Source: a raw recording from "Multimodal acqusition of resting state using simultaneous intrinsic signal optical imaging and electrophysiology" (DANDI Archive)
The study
Sensorimotor cortex of two anaesthetised squirrel monkeys was recorded at rest over 35 sessions, by intrinsic signal optical imaging together with a 32-channel linear electrode array, so that spontaneous blood-related fluctuations can be compared with local neural activity.

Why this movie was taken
It is one session of that collection, not chosen for what it shows. Adult male monkey W, 6 years old, motor/premotor site, no stimulus. No dye or indicator: 630 nm light reflected from the cortical surface is followed, a slow, indirect sign of activity without single-cell resolution. Left: still reference image of surface vessels, repeated in every frame. Right: reflectance change (dR/R), fixed contrast -0.036% (black) to +0.036% (white); mid-gray is none, darker usually more deoxygenated haemoglobin, brighter less. Harsh black-and-white speckle is likely glare, electrode or noise. Imaged at 2 Hz, two raw frames averaged per frame, so about 1 s per frame, 0-159 s; an excerpt (raw frames 364-683 of 1810), already processed by the authors, apparently filtered to slow fluctuations, and lightly smoothed. Motion was not corrected for this clip. Scale not recorded; the view may be rotated or mirrored. The electrode signals are not shown.

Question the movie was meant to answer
Does reflectance of the resting cortex change over time without a stimulus and, if so, where, how fast and in what spatial pattern, in tissue and along vessels?

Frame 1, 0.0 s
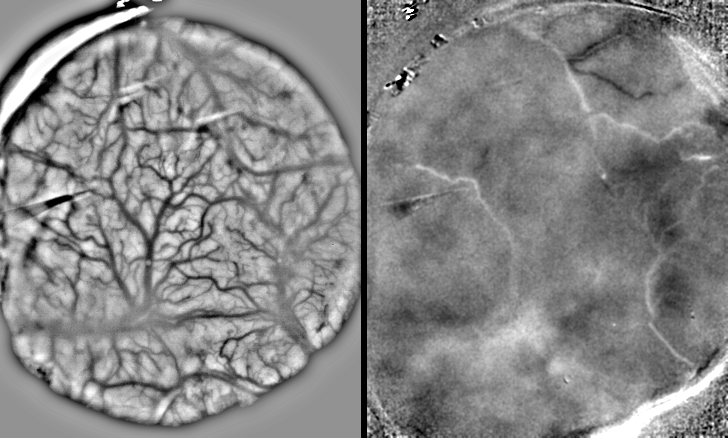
The resting sensorimotor cortex keeps its neurons supplied through pial arteries that send branches down into the tissue and veins that collect blood back at the surface. The reference image shows this network, with fine branches converging on broad trunks that are probably draining veins. When local neurons and astrocytes become more active, oxygen use and arteriolar tone change, and the balance of oxy- and deoxyhaemoglobin shifts over seconds. At 630 nm deoxyhaemoglobin absorbs much more strongly, so darkening usually means more of it and brightening means less. Arterioles can also change tone on their own, in slow vasomotion near 0.1 Hz, and the recording asks what such fluctuations look like without a stimulus.

At this moment the cortex is not uniform. Most of the parenchyma sits near its baseline, but a diffuse brighter territory lies beside the large trunk, suggesting relatively oxygenated tissue, while darker patches flank a bright curved vessel near the opposite margin. Several long, thin vessels are bright and one branching vessel near the edge is dark, so vascular compartments differ in phase or type. The bright ones may be arteries changing calibre, though slight movement could also outline vessels. One frame cannot separate vasomotion from neurally driven change.

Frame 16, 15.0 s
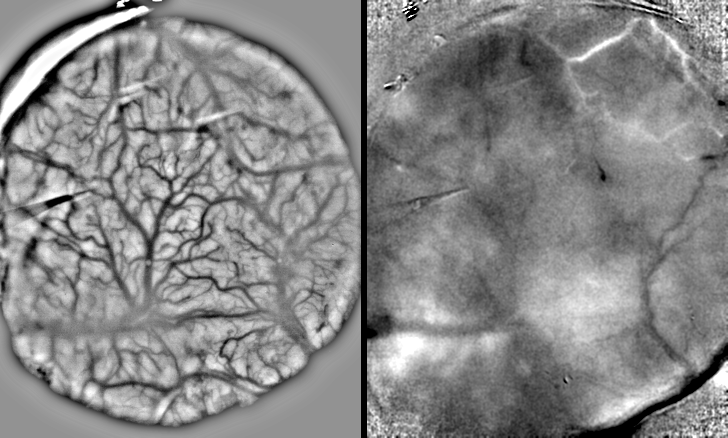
The resting cortex runs through most of a local oxygenation swing with no stimulus. Tissue beside the curved vessel darkens from about 2 s, is darkest around 5–8 s, fades by 10 s and is clearly brighter than baseline at 15 s, suggesting that deoxyhaemoglobin accumulates and is then washed out. The curved vessel itself turns from bright to dark between about 3 and 9 s, its marginal end first, and the small territory it encloses goes the other way, brightest at 7–9 s before it dims again.

The curved vessel follows a broad trunk with converging branches, so it is probably a vein. Its darkening could then mean that it now carries the less oxygenated blood of tissue that was dark seconds earlier, or that it holds more blood. The window edge reverses at about the same time, so slight movement may add to the vessel's change, but hardly explains the broad patch.

Regions are out of step: the large trunk and the tissue beyond it darken at 8–12 s, while the branching vessel near the opposite edge turns from dark to bright. The earlier bright–dark difference was therefore at least partly phase, not fixed vessel type. Vasomotion or spontaneous neural activity could drive this.

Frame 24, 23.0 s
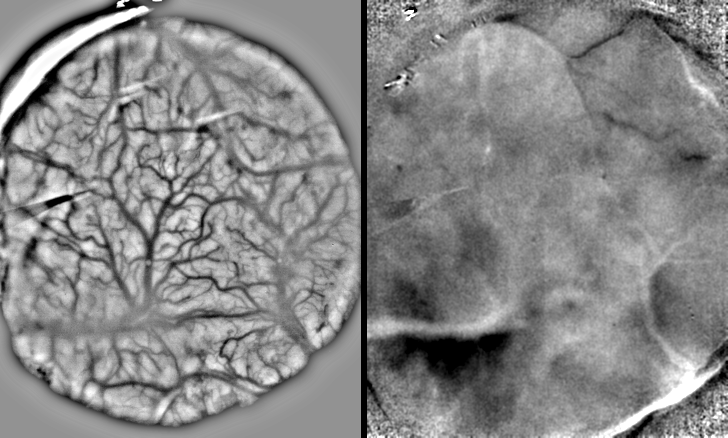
The cortex swings into the opposite phase. Around the large trunk, the bright bands of tissue fade from about 17 s and drop most steeply at 20–22 s. By 22–23 s the tissue is strongly dark, most of all on one side, while the trunk itself has gone from dark to bright. This suggests the oxygenated surge has ended and deoxyhaemoglobin is building up in the parenchyma. If the trunk is a vein, it may now be draining the better-oxygenated blood that filled the tissue seconds earlier.

The curved vessel also brightens as its enclosed territory darkens, returning toward its starting phase after rather more than 20 s. The processing seems to pass only about 0.01–0.1 Hz, so this slow period cannot be set against classic vasomotion near 0.1 Hz. The branching vessel turns dark, and the dark tissue beyond it lightens.

The window edge begins to reverse only at 22–23 s, slightly after the steepest tissue change, so movement may sharpen the vessel outlines but hardly explains the broad, lobed dark patch.

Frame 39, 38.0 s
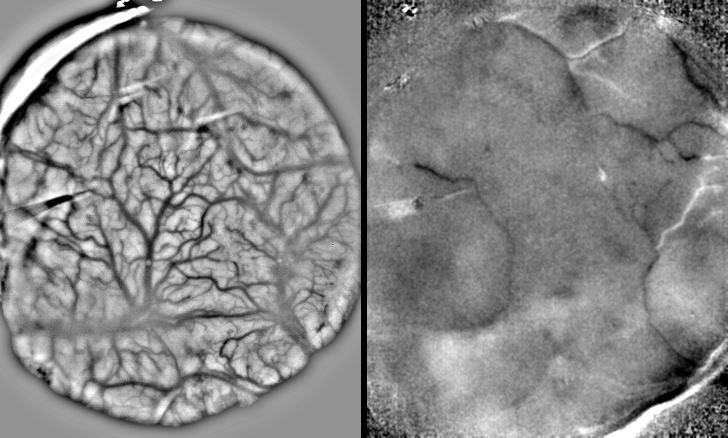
The resting cortex completes another oxygenation swing, and regions turn at different times. Tissue around the large trunk is darkest near 26 s, clears through 30–33 s, and is bright on one side by 36–38 s, suggesting that accumulated deoxyhaemoglobin is being washed out by renewed inflow. With the earlier bright phase near 15 s, this again gives a cycle of roughly 20 s, though the processing's filtering may make it look more regular.

The territory enclosed by the curved vessel recovers progressively. Brightening begins at 30 s toward the vessel's marginal end, and spreads until most of it is bright at 38 s. The vessel stays bright until 33 s and darkens by 36 s, lagging the tissue, as a vein would if it drained blood the tissue held seconds earlier. Its jagged tributary remains bright, so connected segments are not in step.

The window edge stays bright while trunk-side tissue reverses, which weakens movement as the explanation for the broad changes, though not for thin vessel outlines.

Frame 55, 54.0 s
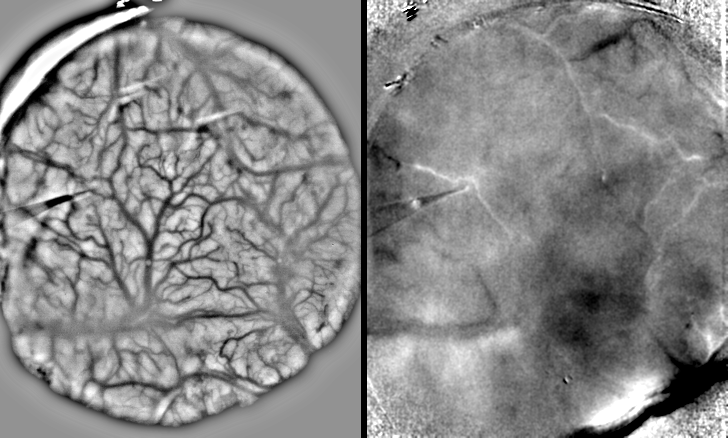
The resting cortex changes as separate patches that keep their own time. A small spot of parenchyma between the large trunk and the curved vessel is brightest at about 41–46 s, fades by 49–51 s, and lies in the darkest part of a broad dark patch at 54 s. This suggests a local oxygenated surge followed by deoxyhaemoglobin build-up. The spot may be a bed fed by a few penetrating arterioles, with either their tone or nearby neurons driving it.

Elsewhere the phase is opposite: tissue beyond the trunk is darkest at 46–47 s and is bright at 54 s. This does not rule out a body-wide pressure or oxygen change, because the processing appears to have removed the signal common to the whole frame, and in functional MRI removing a shared signal can itself create opposing regions [PMC4923135].

The enclosed territory stays largely bright until 51 s, then darkens as its vessel turns from dark to slightly bright. This long phase makes my 20 s cycle look irregular, and the near-simultaneous reversal weakens the lagging-vein reading. Several thin vessels brighten together, so movement may contribute, but the adjacent window edge stays dark throughout the tissue's reversal.

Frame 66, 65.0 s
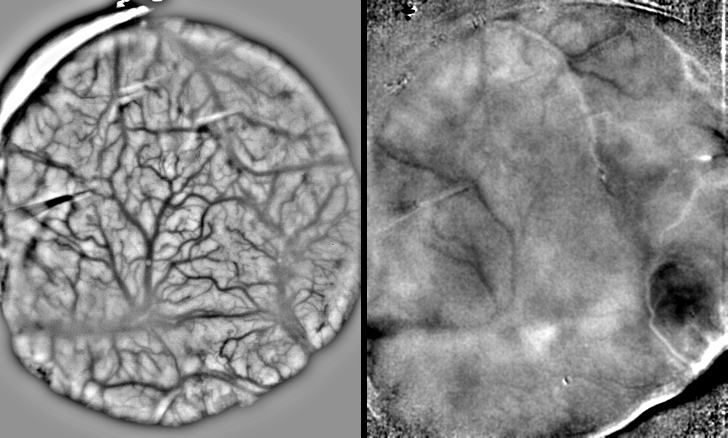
Two neighbouring beds of resting cortex lose oxygenation in sequence and recover separately. The territory enclosed by the curved vessel darkens sharply within about 2 s, is darkest around 57–59 s, eases only partly by 62–63 s and deepens slightly again by 65 s, suggesting a quick rise in deoxyhaemoglobin or blood volume that inflow has not yet cleared. The patch between it and the large trunk, already dark at 54 s, deepens until 56 s, then fades and is bright in places by 65 s. The dark area stops close to the curved vessel, so the two beds probably have different feeding arterioles, with tone or local activity changing independently.

The curved vessel stays bright while its enclosed tissue is dark, again opposite in phase. The trunk turns from dark to bright by 60 s, then darkens toward the margin by 65 s, as the thin vessel system near that margin also goes from bright to dark.

The adjacent window edge reverses as the enclosed territory darkens, so movement may contribute to that onset, but the edge stays bright while the tissue partly recovers.

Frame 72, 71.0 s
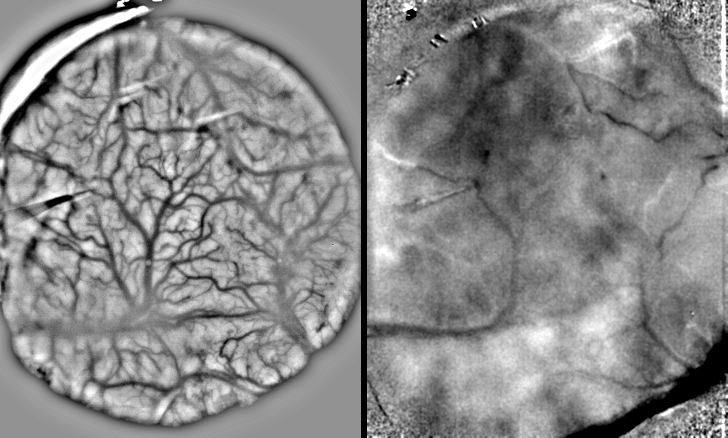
The resting cortex now splits into two large domains moving in opposite directions. Parenchyma on the far side of the window from the large trunk turns from slightly bright to mottled dark, gradually from about 67–68 s, suggesting rising deoxyhaemoglobin or blood volume, while tissue beside and beyond the trunk brightens as if flushed with oxygenated blood. The mottling and one small dark point hint at separate microvascular units, the point perhaps a penetrating vessel. Regional arteriolar tone or neural activity could drive the opposition, though with the frame-wide signal apparently removed, a body-wide change that reaches regions unequally could also look like this.

The trunk and its long branch form one continuous dark line by 71 s, so these connected segments now share a phase.

The enclosed territory passes a second dark trough near 66 s and stays dark until 68 s, then clears quickly to near baseline by 71 s as its curved vessel turns from bright to dark. The adjacent window edge reverses at 67–68 s, just beforehand, so movement may add to the vessel change.

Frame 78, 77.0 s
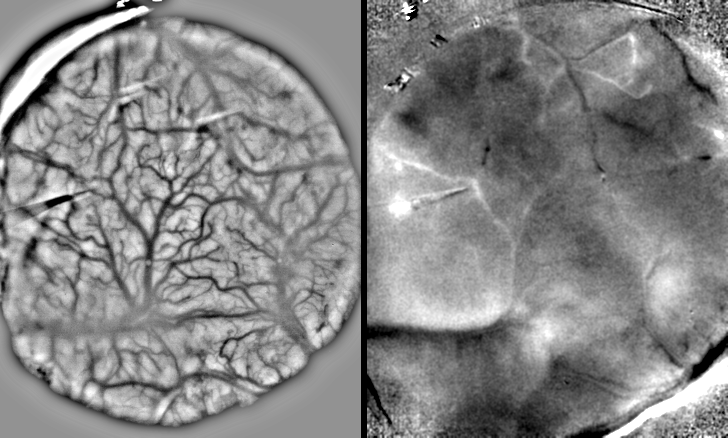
The resting cortex redraws its domains along the large trunk. Parenchyma beyond the trunk loses its bright phase gradually from about 74 s and is dark by 77 s, suggesting that deoxyhaemoglobin or blood volume is rising again. The bed between the trunk and its long branch brightens steadily to a sharp border at these vessels, probably because renewed inflow reaches it from separate feeding arterioles. One bright focus near their junction outlasts the surrounding fade.

The enclosed territory also brightens, strongly by 73–74 s, then contracts to a central core, as if the oxygenated surge were ending from its edges. The far-side domain is darkest around 73–75 s and partly clears, while tissue toward the neighbouring margin darkens.

The long branch turns bright by 76–77 s but the trunk stays dark, so the phase they shared at 71 s was brief. The trunk's paired dark and bright flanks, with a reversing window edge, suggest movement adds to its outline, though not to the gradual, opposite tissue changes.

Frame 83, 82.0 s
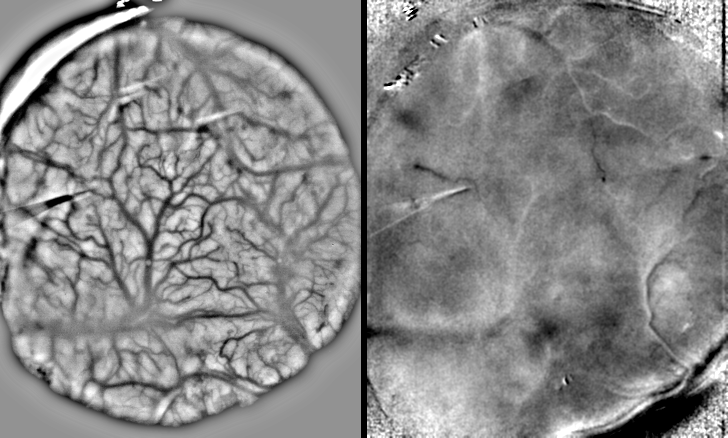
The resting cortex swaps phase across the large trunk. The bed between trunk and long branch loses its oxygenated surge gradually, first in its interior and last in a rim along the trunk, and is near baseline or slightly dark by 82 s. Tissue beyond the trunk clears from about 79 s and is bright by 82 s, probably as fresh inflow washes out deoxyhaemoglobin. The far-side domain also drifts back toward baseline.

Near the trunk's junction with its branch, the bright focus falls steadily through the whole interval, passes baseline just after 80 s and is a compact dark patch by 82 s. It falls by about 0.008% per second, roughly twice as fast as the neighbouring bed, which suggests a small microvascular unit gaining deoxyhaemoglobin or blood volume.

The long branch's marginal segment turns from bright to dark while the branch joining it stays faintly bright. The curved vessel takes on paired bright and dark flanks as the window edge reverses, so movement probably adds there. The core it encloses dims only partly and stays bright, so I called the end of that surge too early.

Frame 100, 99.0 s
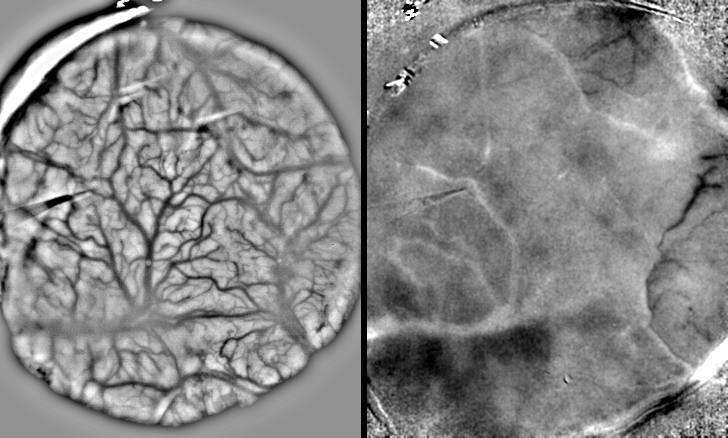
The bed between the large trunk and its long branch goes through an oxygenation surge in which its vessels take part. Tissue along the trunk is dark at 85 s, probably rich in deoxyhaemoglobin, then clears to a bright core by 90–93 s while tributaries around it are still dark. The long branch starts to recover at about the same time as the tissue, from 88–90 s, but peaks some 3 s later, at 96–97 s, and by 99 s it and the finer tributaries form one bright network converging on the trunk. The late peak would fit veins draining the blood that filled the tissue, but the shared onset means the branch does not simply wait for that blood. Movement could still sharpen the outlines, as parts of the window edge also reverse.

The compact patch near the junction deepens by 85 s, then shrinks through 90 s, so it was more than a brief vessel shift. A larger dark patch grows there by 93–96 s. Beyond the trunk, a bright patch peaks near 93–94 s, then turns dark by 99 s with a sharp border at the trunk, suggesting separately supplied beds. The curved vessel and its tributaries are also dark by 99 s, opposite to the trunk system.

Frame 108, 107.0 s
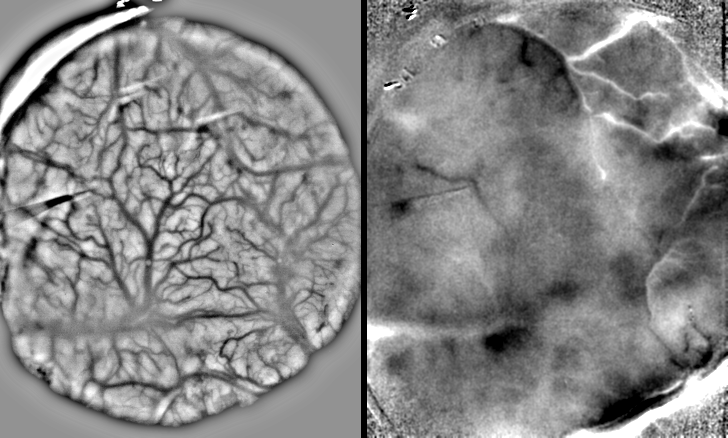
The resting cortex clears deoxyhaemoglobin from the broad domain beyond the large trunk, leaving small foci behind. That tissue saturates the display as dark until 103–104 s, then lightens by 106 s except for a compact patch below the trunk, close to the junction but closer to the trunk's own tissue than the earlier patch was. Another dark spot lies between it and the curved vessel. These probably mark microvascular units where inflow recovers late or local oxygen demand stays higher.

The bed between trunk and long branch is dark inside at 102–104 s and back near baseline with a brighter interior by 106–107 s, so it is recovering, while its rim along the trunk is still dark. The branch fades and its far segment turns dark as this happens, as if a vein were now carrying the earlier, less oxygenated blood. The trunk stays bright, so not all connected segments share a phase.

Across the window, the marginal branching vessels and the curved vessel's jagged tributary turn from dark to bright, while the enclosed territory brightens in part. The glare near the long branch also reverses, so movement may add to these thin outlines.

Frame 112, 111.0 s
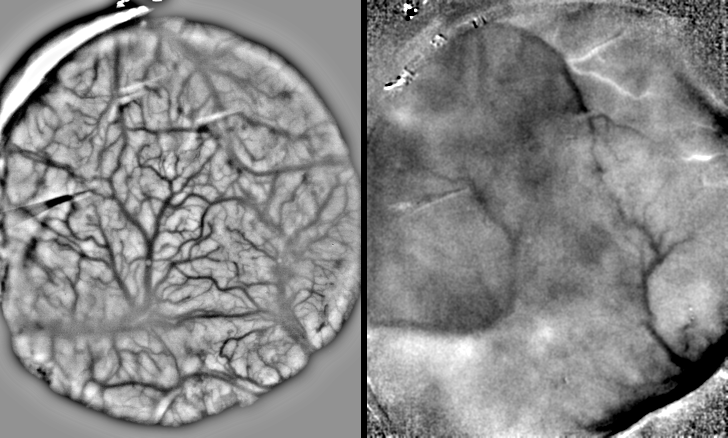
The cortex flushes two beds with oxygenated blood while the vessels bordering them darken. The compact dark patch beyond the large trunk shrinks over 107–110 s and is gone by 111 s, leaving a broad bright domain. Its late recovery fits a microvascular unit where inflow returned last. The spots nearer the curved vessel fade too, and its enclosed territory becomes almost uniformly bright.

The curved vessel turns from bright to dark. Its marginal segment and short stubs at its branch point are already dark by 108 s, its middle by 109 s, and its finer tributaries by 110–111 s, forming a converging, vein-like tree. Deoxygenated blood draining simply from tributaries to margin should darken the fine branches first, so a change in venous volume may contribute. The adjacent window edge darkens too, so movement could sharpen the tree.

The trunk darkens along a sharp border, while the bed on its other side dims, darkest beside it. The far-side domain also darkens gradually, so the recovery is uneven between regions.

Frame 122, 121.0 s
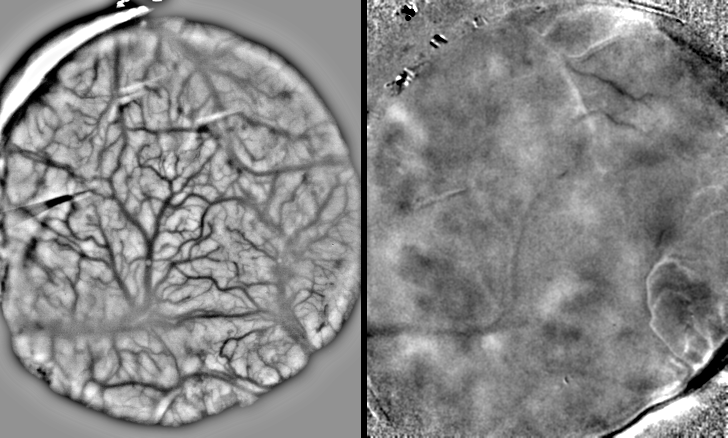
The cortex uses up its oxygenated surge, and its large domains break into smaller patches. The bed enclosed by the curved vessel is brightest around 113–114 s, fades by 118 s and has a mottled dark core by 121 s, suggesting that deoxyhaemoglobin or blood volume is rising again. Beyond the trunk, the bright focus near the junction intensifies by 113 s and lasts until 116 s. It then fades as small dark patches appear between it and the curved vessel, so these microvascular units probably turn at different times. The far-side domain meanwhile lightens toward baseline.

The curved vessel's tree is most sharply dark at 113–114 s and fades from its fine tributaries first. The vessel is bright near its branch point at 119 s, while its marginal segment is still dark, and along most of its length by 121 s. That order and delay fit a vein carrying the flushed blood toward the margin, more simply than the earlier darkening did. The adjacent window edge is still mostly dark at 119 s, though its partial brightening by 121 s means movement may sharpen the outline.

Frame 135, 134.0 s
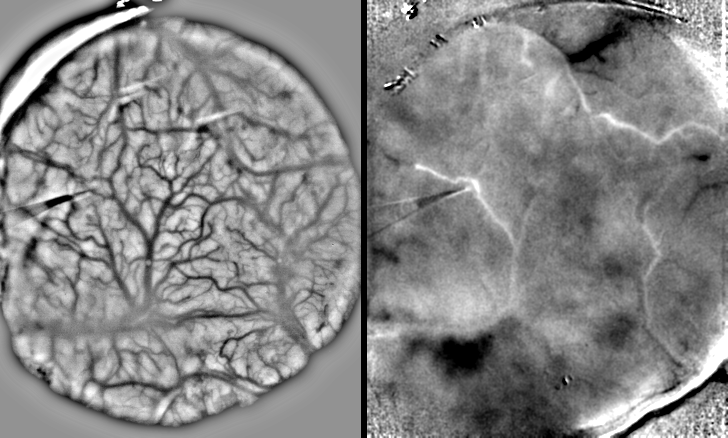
The cortex again swaps oxygenation phase across the large trunk, this time more strongly. The bed between trunk and long branch is darkest at about 123–124 s, clears by 128 s and is bright along the trunk by 132–134 s, suggesting that renewed inflow washes out deoxyhaemoglobin. Beyond the trunk, tissue darkens steadily over about 5 s from 122 s and saturates the display by 128 s. It then contracts to a compact core as weaker darkening spreads around it, probably a microvascular unit with a large local rise in deoxyhaemoglobin or blood volume.

The trunk is bright at 125 s while the adjoining bed is still dark, so simple drainage of that bed cannot explain every trunk reversal. Movement may sharpen its straight border with the dark patch, but the patch persists as the trunk fades.

The long branch's outer segment brightens by 128 s, and the part nearer the trunk by 132–134 s, an order compatible with venous flow. Across the window, a marginal vessel darkens while a neighbouring one brightens; window edges also reverse, so movement may contribute.

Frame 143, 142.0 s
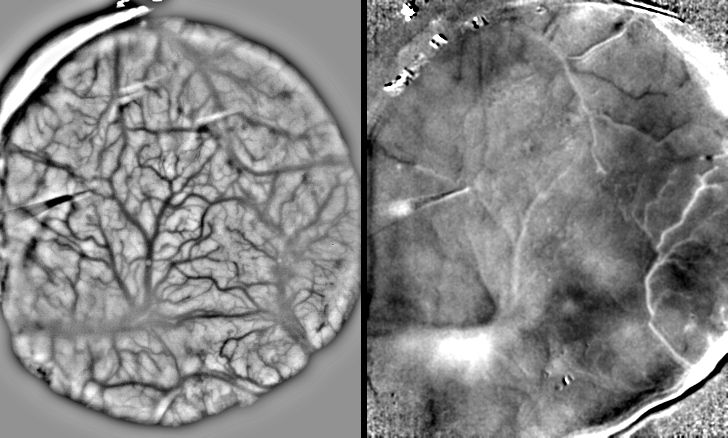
The cortex drains its flushed bed while the strong dark patch across the trunk clears. The bed between trunk and long branch fades from about 134 s and averages baseline by 139 s, with a bright remnant beside the junction and dark tissue toward the margin. Brightness meanwhile shifts along the vessels: the branch's outer segment fades from 134–135 s, while its inner segment and the trunk form a continuous bright channel by 137–139 s. This would fit oxygenated blood passing downstream through a converging vein, but the trunk peaks at about 137 s and the inner segment only near 141 s, so the order is mixed.

The compact dark core shrinks from 135 s, and the same place brightens smoothly through baseline near 139 s to saturate at 141–143 s, as if deoxyhaemoglobin were washing out and fresh inflow then overshooting. The window edge and the glare near the long branch also change in this time, so movement may sharpen the trunk's border, but the rise is too gradual to be a single shift.

A separate bed between the trunk and curved vessel darkens from about 134–136 s and is darkest near 141 s, probably gaining deoxyhaemoglobin. The curved vessel and its jagged tributary brighten as their enclosed tissue darkens, again out of phase.

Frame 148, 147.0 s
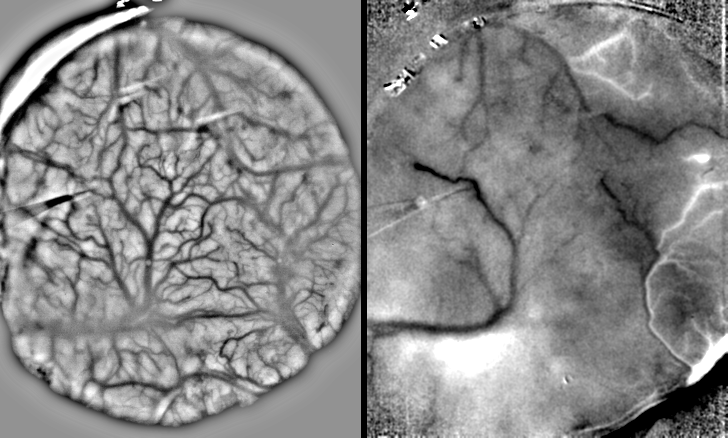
The cortex washes deoxyhaemoglobin out of several beds while the vein-like network beside them darkens. The dark patch between trunk and curved vessel fades steadily from about 143 s and is almost gone by 147 s. The enclosed territory lightens too, to a small dark core. The bed between trunk and long branch brightens toward the margin, but a fan of tissue around a small tributary near the junction stays dark, probably a microvascular unit that recovers late.

The trunk darkens first, at 142–143 s, then the branch's outer segment about 1 s later and its inner segment by 146 s. Within the branch this order is compatible with venous flow, but the trunk leads it, so blood arriving from the branch cannot explain the trunk's change; rising venous volume, drainage from elsewhere or movement could contribute, since the window edge and nearby glare also change.

The bright patch beyond the trunk persists and widens, so its rise was lasting. The curved vessel stays bright, while a marginal branching vessel turns bright and its neighbour dark, so vessels remain out of phase across the window.

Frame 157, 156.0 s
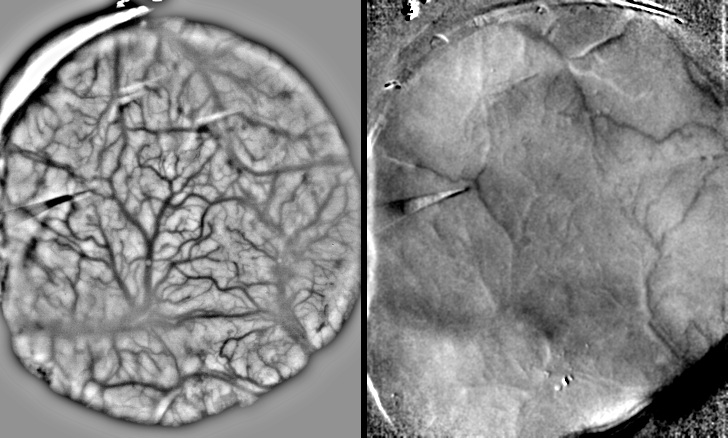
The cortex relaxes from strong local contrasts into broad, weak domains as its vessels lose or reverse phase. The enclosed territory clears its dark core and is bright by 152 s, suggesting deoxyhaemoglobin washout. Its curved vessel goes from bright to dark, as does one tributary; the jagged tributary, already dark, briefly shares their phase, then fades. The window edge reverses between 148 and 150 s and the vessel gains paired bright and dark flanks, so movement probably contributes to this fast switch, but the tissue goes on brightening afterwards.

The trunk starts to recover from about 148 s and blurs from 152 s, while the long branch is darkest at 149–150 s, stays dark until 153 s and is faint by 156 s. The trunk again leads by 2–3 s, against venous flow, so a volume change or movement explains this better than passing blood.

Beyond the trunk, the saturated patch dims into a wide, weak brightness. Tissue near the junction darkens around a small focus, probably gaining deoxyhaemoglobin, while the far-side domain brightens by 150–152 s. Recovery therefore remains uneven between regions, although the processing would hide any part of it shared by the whole frame.

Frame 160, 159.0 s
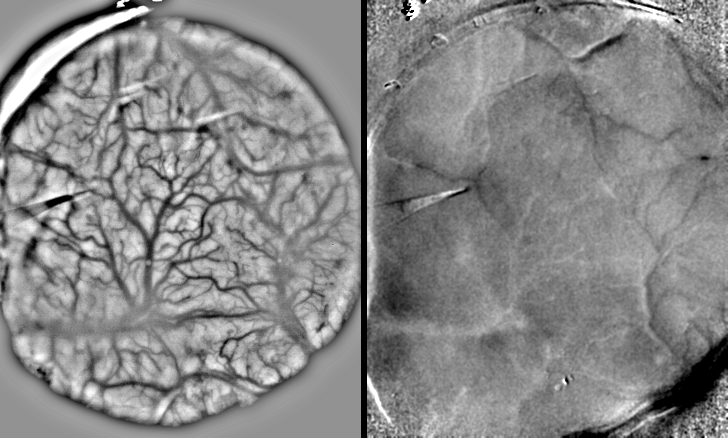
The cortex now fills its vein-like trunk with a brighter signal while the neighbouring tissue loses contrast. By 157 s a tributary is bright up to the junction. The junction and adjoining trunk brighten by 158 s, and by 159 s the trunk is a continuous bright line toward the margin, with fine tributaries faintly bright. This order would fit better-oxygenated blood draining through a vein, unlike the last two trunk reversals, which the trunk led. It rests on steps of about 1 s, however, and the long branch's outer segment is still dark, so only part of the tree takes part.

Tissue along the trunk darkens less widely, contracting to a core near the margin, and the dark focus near the junction fades, probably as deoxyhaemoglobin washes out. Beyond the trunk, the broad brightness decays as dark patches form near the margin and junction. The curved vessel reverses to bright as its enclosed territory dims, though the window edge beside it also changes, so movement may contribute.

Without a stimulus, the resting cortex has kept fluctuating over seconds to tens of seconds, in regional patches; whether neurons or vessel tone drive them remains open.

